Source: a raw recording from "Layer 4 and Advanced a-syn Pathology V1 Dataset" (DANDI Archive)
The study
Alpha-synuclein preformed fibrils, which seed Lewy-like aggregates, were injected into mouse primary visual cortex (V1). Neuronal calcium was then imaged there in vivo, in layer 4 at 3-6 months after injection and, in another mouse line, at a later stage. The files do not say whether this mouse received fibrils or was a control.

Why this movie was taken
It is one of many runs collected to follow V1 activity, with visual stimulation or spontaneous. This run, 4 months after injection, is labelled DG, read as drifting gratings; stimulus times are not stored. A live Scnn1a-Cre:GCaMP8s mouse was imaged by two-photon microscopy. GCaMP8s, mainly in layer 4 excitatory neurons, brightens when they fire; it does not label aggregates. Left: fluorescence, fixed contrast. Right: same field as dF/F above each pixel's 30th percentile in this clip, 0% (black) to +119% (white); fine speckle is noise and embossed edges are tissue motion. Drops below baseline are not shown. The clip covers 59.6 s of a longer run (raw frames 410-1009 of 1500, 10 Hz), four raw frames averaged into each, about 0.4 s per frame, so faster events are blurred. Frames were rigidly aligned (largest shift 1 px) and lightly smoothed. Spatial scale is not recorded; orientation may be rotated or mirrored.

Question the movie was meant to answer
Which labelled cells in this V1 field change in calcium signal during the run, when, and how are any changes distributed across cells and time?

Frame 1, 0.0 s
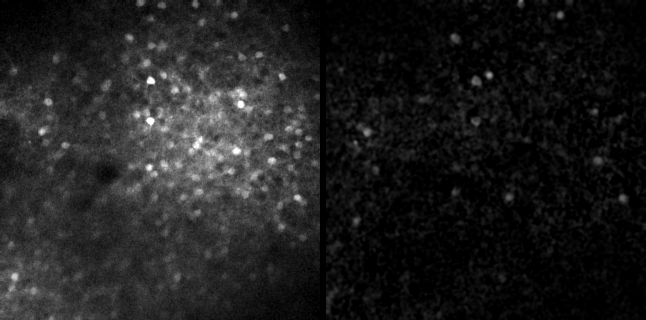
These are layer 4 excitatory neurons in the visual cortex of a live mouse, the main cortical targets of visual input from the thalamus. When one fires, calcium enters through voltage-gated channels and GCaMP8s brightens; as calcium is pumped out, the signal fades over hundreds of milliseconds. The labelled somata crowd into a dense patch amid a diffuse glow of dendrites and axons, with fewer cells elsewhere, probably because expression is uneven or the plane crosses layer 4 obliquely. The dark round gap beside the patch is probably a blood vessel. Resting brightness also reflects how much sensor a cell holds, so a bright cell is not necessarily firing.

The run asks which cells fire, and whether together or separately. In V1, gratings normally recruit neurons tuned to their orientation and direction. Fibril-seeded synuclein could disturb this, but this mouse's treatment is unknown and aggregates are not labelled.

The network is now sparsely active: roughly a dozen scattered somata sit modestly above baseline, including the two very bright cells at the patch's edge, while most neighbours and the neuropil stay near baseline. That argues against a population-wide burst at this moment. One frame cannot show whether these signals are rising or decaying, or whether a stimulus is on.

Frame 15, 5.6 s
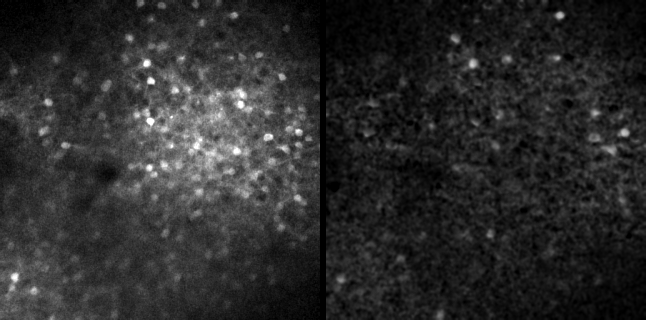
Activity passes from one small set of layer 4 neurons to another, and one cell dominates. A neuron at the side of the patch farthest from the vessel-like gap jumps from about 20% to over 100% above baseline at 1.2 s, holds near that level until 4.4 s, then declines but is still well above baseline now. GCaMP8s fades within hundreds of milliseconds after brief firing, so a signal lasting over 3 s probably means sustained or repeated spiking. Its close neighbours do not share that time course, which argues against a common local drive.

Several cells active at the start have faded. By 5.6 s a different group is up, including a soma just above one of the two very bright cells, a neuron at the upper margin that has been climbing since about 4.4 s, and a few near the dominant neuron. The neuropil is also raised across the field. Shared input could do this, though embossed edges suggest slight tissue movement contributes. A grating recruiting tuned cells could explain the turnover, as could spontaneous activity; stimulus timing is unknown.

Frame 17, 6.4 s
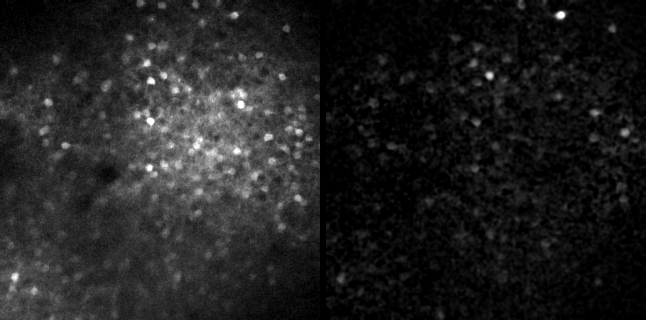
The active set keeps turning over cell by cell. The soma above one of the two very bright cells, up at 5.6 s, decays through 6.4 s, while a neuron right beside it switches on at 6.0 s and is stronger by 6.4 s. A neuron at the upper margin of the labelled region, already raised at 5.6 s, climbs to become the strongest responder. Rising over successive 0.4 s frames is slow for GCaMP8s, so these two cells probably keep adding spikes rather than firing one brief burst.

On the far side of the patch, one soma falls back to near baseline, but a nearby one stays up. Opposite trends in adjacent cells fit separate tuning or spontaneous firing better than a shared local drive.

The diffuse neuropil signal drops by 6.4 s. That could mean less activity in dendrites and axons, but a small focus shift could also do it, so modest simultaneous dimming of somata needs caution.

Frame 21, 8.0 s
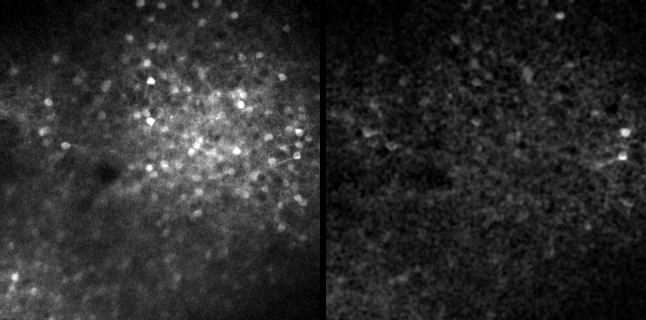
The earlier responders wind down while activity shifts to a pair of neurons on the far side of the patch. The cell at the upper margin fades steadily from 6.4 s, and the neuron beside the very bright cell drops sharply by 6.8 s, as expected once spiking slows and calcium is cleared. On the far side, one soma stays raised throughout and strengthens at 7.6-8.0 s. The neuron just below it appears abruptly at 8.0 s, with a thin process, probably a dendrite, running toward the patch.

Firing could explain this, since spikes can carry calcium into dendrites. However, the process also becomes visible in the raw fluorescence just as other cells change outline and embossed edges appear, so a focus shift may have brought it into the plane. The neuropil falls to a low at 7.2 s and then rises broadly by 8.0 s. That might be shared input, but movement makes a population-wide response uncertain; persistence would help separate the two.

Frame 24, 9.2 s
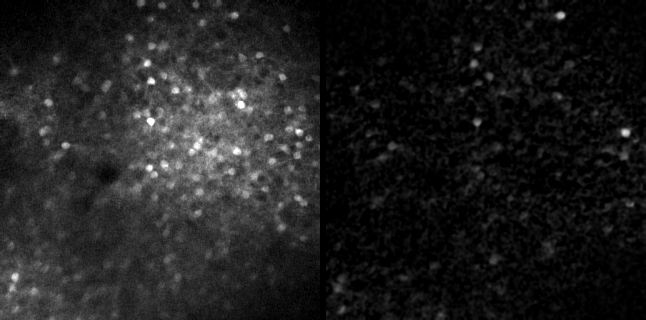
Most of the brief, widespread rise collapses, leaving a few neurons that are probably still firing. On the far side of the patch, the upper soma of the pair peaks at 8.4 s and stays strongly raised through 9.2 s, so its spiking is probably sustained. The lower one fades from 8.4 s and its process is gone by 8.8 s.

At 8.4 s other thin processes appear at the upper part of the patch, and they too largely vanish by 8.8 s. The tissue jumps slightly at the same moment, so movement probably exposes or sharpens these processes. The broad neuropil rise began at 8.0 s, before that jump, and almost no soma dimmed as it came up, so brief shared input remains a reasonable explanation for the diffuse part. It does not persist, falling to a low by 9.2 s.

Against this falling background, the upper-margin neuron climbs again to a second peak around 8.8 s, suggesting renewed spiking. The lower of the two very bright cells and a soma just above the other also rise by 8.8 s and remain up at 9.2 s, so activity stays sparse and scattered.

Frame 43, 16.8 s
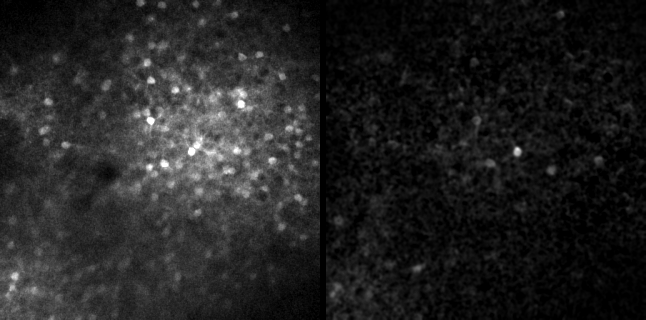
Activity keeps passing between small sets of neurons, with no sign of one population burst. The long-active far-side soma and the upper-margin neuron weaken by 10.4 s. The far-side cell outlasts 11.6 s but is faint by 12.8 s, as expected when spiking slows and calcium is cleared.

By 11.6 s a different far-side neuron, two cells near the lower far margin and one below the patch are up; most are near baseline by 12.8 s. A neuron in the lower patch is raised at 14.4 s, only weakly at 15.6 s and again at 16.8 s. By then a central neuron has switched on and become the strongest responder. The far-side neuron from 11.6 s also returns weakly, probably from renewed spiking.

The field-wide signal is lowest near 10.0, 13.2 and 15.6 s, even outside the patch. The fine structure of the tissue is well preserved in these troughs, so loss of focus is unlikely. Reduced neuropil activity would fit, though a field-wide brightness change cannot be excluded, so the lower-patch neuron may not have paused.

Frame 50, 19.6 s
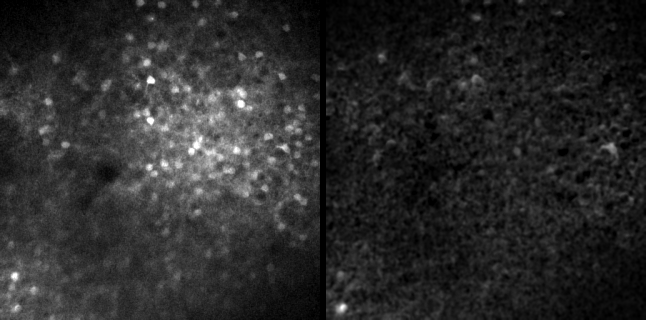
Activity shifts from the central neuron to a cell in the separate small cluster below the vessel-like gap, well outside the dense patch. The central neuron stays high at 17.2 s, then fades stepwise to about a third above baseline by 19.6 s. That is slow for GCaMP8s after one brief burst, so its spiking probably tapered rather than stopped. The far-side neuron that had returned weakly strengthens briefly at 17.2 s and is much weaker by 18.4 s, so these two cells do not decay together.

In the small cluster, a soma that is not clearly raised at 17.6 s is the strongest responder by 18.4 s and remains so at 19.6 s, suggesting sustained spiking. The brighter soma above it starts rising first, is clearly up at 17.6 s, peaks at 18.0 s and has weakened by 19.6 s. Shared input to the two is possible, but their time courses differ.

At 19.6 s the neuropil rises across the field and a branched shape stands out on the far side, growing from a weak signal at 18.8 s. The tissue moves very little, so a soma and dendrite filling with calcium is plausible, though the irregular, embossed edges nearby mean slight movement may sharpen its outline.

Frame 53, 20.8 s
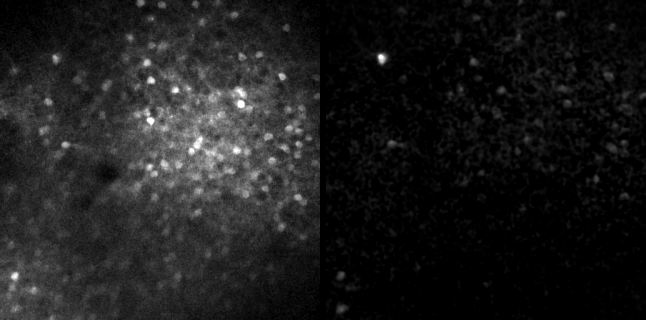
Activity now jumps to a solitary neuron well outside the dense patch, on the vessel-like gap's side but nearer the upper margin. It is only faintly raised through 20.0 s, switches on abruptly by 20.4 s and stays the strongest responder at 20.8 s. So steep a rise fits a burst of spikes better than the gradual climbs seen earlier. Fine processes radiate from it at 20.4 s, probably dendrites filling with calcium. A weaker neuron just above the gap also rises with a process toward the patch, so a focus change may contribute, though it would not readily explain one cell's dominance while the background falls.

Several scattered patch somata rise modestly at 20.4 s and weaken by 20.8 s with the field-wide signal, so brief shared input is uncertain. The small-cluster responder declines over successive frames, from over 90% at 19.6 s to about 30% by 20.8 s, so its spiking probably slowed.

The branched far-side shape at 19.6 s resolves into a rounded, still-raised soma, which supports firing there.

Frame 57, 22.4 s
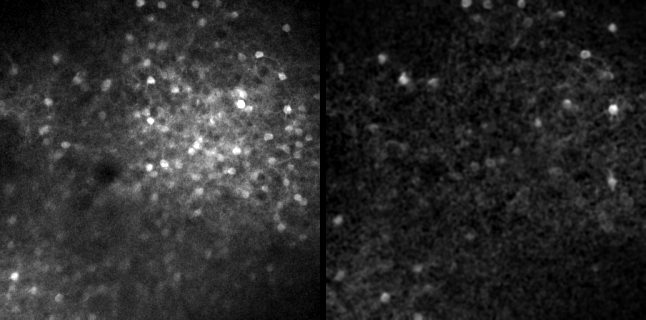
Activity spreads from one dominant neuron to a scattered set, the broadest recruitment since the brief rise at 8.0 s. The solitary neuron fades gradually from 21.2 s and is only moderately raised by 22.4 s, so its spiking probably tapered. A cell nearby, toward the patch, is rising by 22.0 s and strong by 22.4 s, suggesting added spikes.

Most others brighten abruptly between 22.0 and 22.4 s: a far-side soma that becomes the strongest responder, another below it, cells along the upper margin and a few near the small cluster. The neuropil starts to rise by 22.0 s and is raised nearly everywhere by 22.4 s. Shared input, perhaps a grating or a state change such as arousal, could do this; in layer 2/3 of mouse V1, neuropil responds strongly and reliably to moving gratings [PMC5519560].

Thin processes and ring-like outlines appear at the same time, but the tissue holds its position and texture and hardly any soma dims, so a focus shift is not well supported. A field-wide brightness change could add to the diffuse rise. It would not explain the strongest far-side soma, which jumps from about 15% to 100% above baseline while most neighbours gain little.

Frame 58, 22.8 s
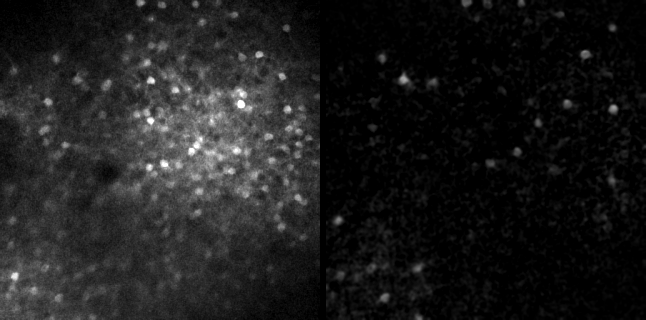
The broad rise collapses within one 0.4 s frame, leaving a scattered set of neurons that probably did fire. Neuropil across the patch falls to near baseline, and the thin processes vanish with it. GCaMP8s could lose much of a brief signal in that time. Unlike at 8.4 s, the tissue neither moves nor changes texture, so a short shared volley or a field-wide brightness change explains the widespread component better than a focus shift.

The strongest far-side soma dims but stays clearly raised, as expected for calcium being cleared after spiking. The one below it fades more and loses its process, so its response was probably briefer. Two patch somata nearer the centre, the upper-margin neuron and the strong cell beside the solitary neuron hold up against the falling background.

In the lower patch, two neighbouring somata now stand out, one of them the central neuron that led at 16.8 s. Both had already risen modestly at 22.4 s and change little now, so they emerge mainly because the neuropil around them falls; they probably joined the same brief recruitment. Neuropil around the small cluster stays slightly raised, which could be local activity.

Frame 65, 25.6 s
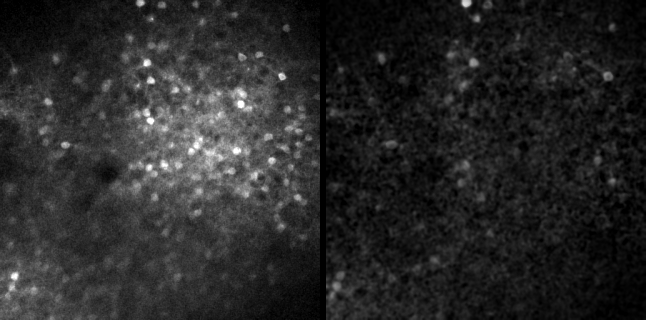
The earlier ensemble winds down almost completely before a new one forms. The strongest far-side soma and the lower-patch cells fade from 23.2 s and are near baseline by 24.0 s, as expected when spiking slows and calcium is cleared. The strong cell beside the solitary neuron lasts longer but fades by 25.2 s, while the solitary neuron stays modestly raised.

Activity then jumps to a neuron at the uppermost edge of the field, which is faint at 24.0 s, strong by 24.8 s and still strong at 25.6 s, so it probably keeps spiking. A short process and small body just below it rise too. A far-side soma peaks at 25.2 s and weakens by 25.6 s, just as a soma on the patch's upper vessel side and another near the far upper margin switch on. This staggered recruitment argues against one synchronous volley.

Neuropil also rises broadly from 25.2 s. The tissue holds its position and texture, so shared input or a field-wide brightness change is likelier than a focus shift, even though a process appears beside the far upper soma.

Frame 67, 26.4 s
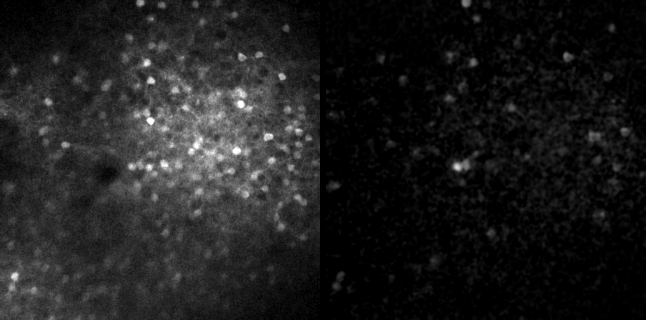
Activity jumps to two adjoining neurons at the patch edge beside the vessel-like gap. The one nearer the patch is weakly raised at 25.6 s, and both are strong by 26.0 s. By 26.4 s the one nearer the gap is the strongest responder while its partner fades, so any shared input did not give them the same time course; probably one kept spiking as the other slowed.

The uppermost neuron weakens by 26.4 s, consistent with calcium clearance after its spiking slowed. Near the far upper margin, the soma active at 25.6 s fades as a neighbour peaks at 26.0 s and then declines. Two far-side somata become clearer by 26.4 s, so turnover remains cell by cell.

Neuropil falls across most of the field by 26.4 s, so the rise from 25.2 s did not last. A process near the gap becomes clearer in the raw fluorescence, but the tissue is otherwise steady, and the cell nearer the gap strengthens against a falling background, which favours real firing.

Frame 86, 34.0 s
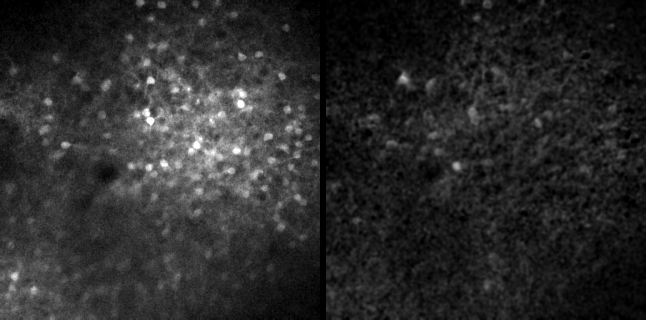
Activity drains to one of the quietest stretches so far, then a few cells and the diffuse signal rise together. By 27.6 s the neuron near the far upper margin is the strongest responder, with three far-side somata also up while the gap-side pair weakens. By 28.8 s these signals are faint or gone, consistent with calcium clearance once spiking slows. The far-upper neuron stays modestly raised through 32.8 s, suggesting continued low-rate spiking, and a few cells, including one in the upper patch, rise briefly around 30.4 s.

The gap-side neuron is strong again from 33.2 s, so it probably resumed spiking. The strong cell beside the solitary neuron, last up around 22.4 s, reappears at 33.6-34.0 s; the solitary neuron itself stays at baseline. At 34.0 s the neuropil rises nearly everywhere, and about a third of the somata visible at rest also rise while almost none dim. Shared input fits this. A field-wide brightness change could contribute, and embossed edges show slight tissue movement, but the lack of dimming somata argues against a focus shift.

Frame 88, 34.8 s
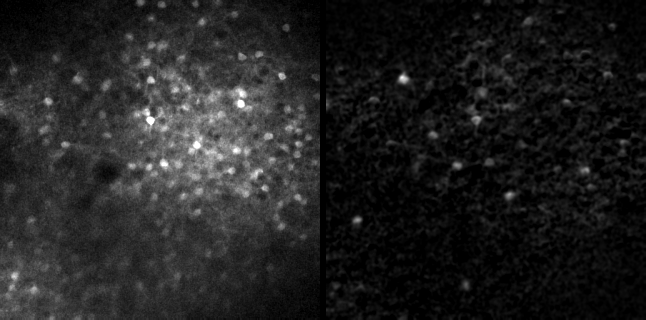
Activity condenses from the diffuse rise at 34.0 s into a handful of widely separated neurons. The cell beside the solitary neuron strengthens by 34.4 s and stays the strongest responder at 34.8 s while neuropil falls, so it probably keeps firing. The gap-side neuron holds, then weakens somewhat by 34.8 s, probably as its spiking slows.

Three somata emerge by 34.4 s: one at the lower patch margin, one on the far side, and one outside the patch between the gap and the small cluster. All remain clear at 34.8 s. Their near-joint onset could reflect shared drive, perhaps a grating, but most neighbours do not join.

A very bright cell on the patch's vessel side also rises. The tissue shifts slightly at 34.8 s, giving embossed edges and bright rims across the patch, so movement probably shapes this cell's outline even if it is firing.

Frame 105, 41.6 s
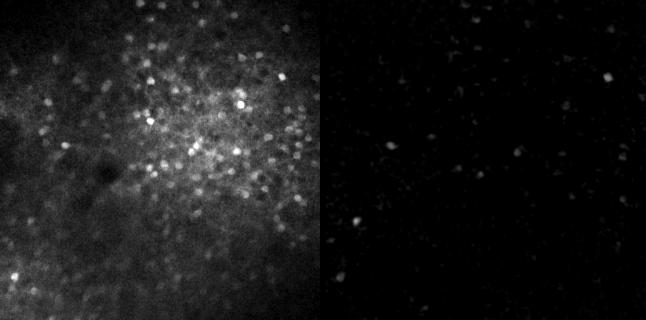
One neuron at the patch's far upper corner takes over with the longest strong response since 34.8 s. It starts as a ring with a dark centre at 36.0 s, as expected for a sensor largely kept out of the nucleus, fills in as the strongest responder by 36.4 s and stays high through 40.4 s. Calcium clears too fast for one burst to explain this, so spiking was probably sustained or repeated, perhaps to a preferred grating.

The 34.8 s group meanwhile disperses. The cell beside the solitary neuron falls to about half its peak by 36.0 s and tapers on, and the lower-margin neuron fades, while the gap-side neuron stays up until 38.4 s. The very bright vessel-side cell peaks at 35.2 s and remains raised at 36.0 s after its process vanishes, so firing probably contributes.

By 40.4 s, the neuron above the gap and the one between the gap and small cluster strengthen again. At 41.6 s the whole field dims without losing fine structure, so some fading may reflect lower neuropil signal or brightness, but a small-cluster soma emerges despite it, suggesting new firing.

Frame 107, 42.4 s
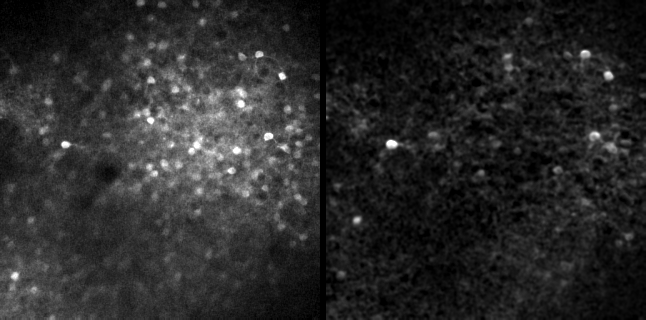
Activity re-forms as a few strong responders while the diffuse signal rises broadly. The neuron above the gap dips with the field at 41.6 s, recovers at 42.0 s and becomes the strongest responder at 42.4 s, with a process reaching toward the patch. The far-upper-corner neuron also strengthens, extending its long response and probably its spiking. A neighbour above it appears as a bright cap at 42.0 s and is strong by 42.4 s, when two adjoining far-side somata also emerge abruptly.

Near-joint onset could reflect shared input: dozens of somata brighten at 42.4 s and almost none dim. The tissue texture does change at the same moment, though, and thin processes and cap shapes appear with these cells. A small movement or focus shift therefore probably sharpens the cap-like far-side cells, but one that only exchanged cells in and out of the plane would dim others too.

Against that background, the small-cluster soma weakens slightly, and another far-side soma raised at 42.0 s gains nothing by 42.4 s, so not every cell joins the rise.

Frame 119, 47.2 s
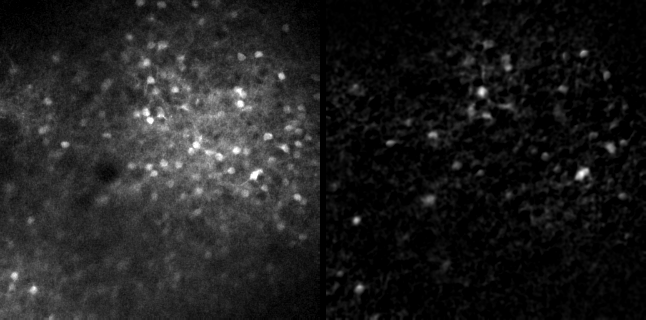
Two long responses end here as new cells take over. The far-upper-corner neuron and the neuron above the gap stay up through 46.4 s, the latter strengthening again at 44.4 s, but both are weak by 47.2 s. Their sustained or repeated spiking probably slowed, but the tissue shifts and its fine texture changes from about 46.4 s, and more than half of the visible somata dim at 47.2 s, so a change of plane could exaggerate these endings. The corner neuron's cap-like neighbour fades by 43.2 s and partly returns by 46.4 s.

The lower of the adjoining far-side pair becomes the strongest responder at 44.0 s against a low background and stays raised as its partner fades by 44.8 s, so it was probably firing.

Neuropil and scattered somata rise by 46.4 s, then the diffuse signal collapses. A lower far-side neuron, moderate at 46.4 s, leaps at 46.8 s and is still strong at 47.2 s, as an upper-patch neuron climbs and the lower small-cluster soma switches on. New spiking is probable, since they brighten while most cells dim, but processes appear in raw fluorescence beside patch cells, so the shift may contribute there. The small-cluster cell, far away, suggests activity is not confined to the patch.

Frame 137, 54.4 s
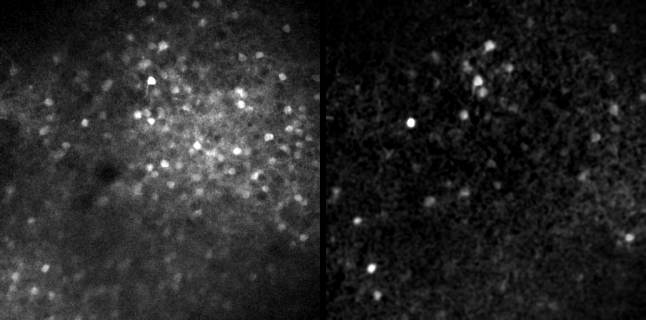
Activity settles into a small set of cells that stay up for seconds, rather than passing quickly between cells. An isolated neuron outside the patch, above and to the side of the vessel-like gap, switches on by 48.4 s and remains a strongest responder at 54.4 s. A neuron near the upper patch margin is strong by 48.8 s and persists despite weakening at 52.0 s. The upper-patch neuron from 47.2 s stays raised as its bright neighbour joins from 49.6 s, nearing double its baseline by 51.2 s, and a small-cluster soma switches on strongly at 50.4 s. The neuron between the gap and the small cluster, up since about 40 s, also stays raised. Signals this long suggest sustained or repeated spiking, perhaps under shared drive, though the staggered onsets argue against one volley.

Meanwhile the lower far-side neuron fades by 49.2 s, probably as its spiking slows, and returns moderately at 54.0 s. By 54.4 s another small-cluster soma and one at the lower far margin emerge.

The tissue texture settles into a slightly different state after about 49 s and some previously bright somata stay dimmer, so the imaged plane has probably shifted. One shift cannot explain onsets spread over 2-3 s, but it could offset apparent levels.

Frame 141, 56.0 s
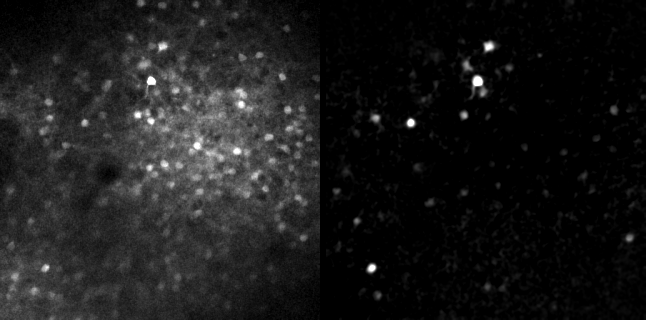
The neurons that were already active keep going while the diffuse signal around them drains away, so activity becomes sparser but stays strong in a few cells. The very bright neuron in the upper patch, already near double its baseline, rises further at 55.2 s to the top of the displayed range and stays there through 56.0 s, probably with added spikes. Its process, probably a dendrite, brightens with it at 55.2 s, then falls by about half at 56.0 s with the neuropil but remains visible. Dendritic calcium probably contributes, though out-of-focus neuropil adds to the process's signal. The adjacent upper-patch neuron fades instead, so the two are not simply following one shared drive.

The isolated neuron, the upper-margin neuron and the stronger small-cluster soma stay high, suggesting continued spiking. A soma farther from the patch, beyond the isolated neuron, emerges by 55.2 s and stays up. A far-side soma peaks briefly at 54.8 s and decays, while the lower far-margin and second small-cluster somata also weaken.

Neuropil drops nearly everywhere by 56.0 s. Less shared activity could do this, but so could a focus or brightness change, which would also exaggerate the modest fading.

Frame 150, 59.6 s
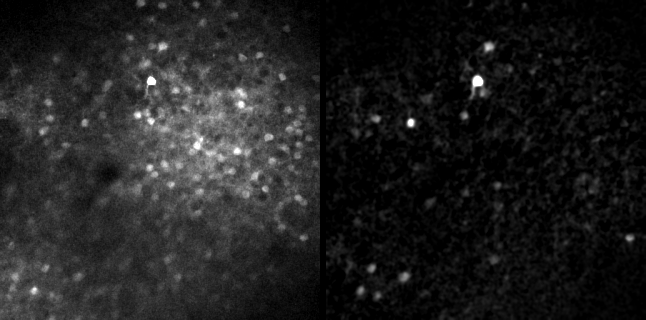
Activity hands over from cell to cell within the small cluster while one patch neuron keeps firing. The very bright upper-patch neuron stays at the top of the displayed range throughout, so its spiking is probably sustained, although its process weakens around 58.0 s and returns by 59.6 s. The strongest small-cluster soma instead fades stepwise to about half its earlier signal by 59.6 s, too slowly for one brief burst. A neighbour below it switches on at 57.2 s and stays up, and a soma on the cluster's patch-facing side joins at 58.8 s. Staggered onsets fit separate drive better than one volley.

A lower-patch neuron rises at 57.2 s and tapers toward baseline. The upper-margin neuron weakens until 58.0 s and rebounds by 58.8 s. The isolated neuron weakens until 58.8 s, then rebounds strongly by 59.6 s, when the soma beyond it also returns; renewed spiking is likely, but a local focus change could help. Neuropil only fluctuates.

Across the clip, single-cell firing is sparse and mostly staggered, in brief and seconds-long responses, punctuated by broad rises that may be shared. Without stimulus times or treatment, neither tuning nor a synuclein effect can be inferred.

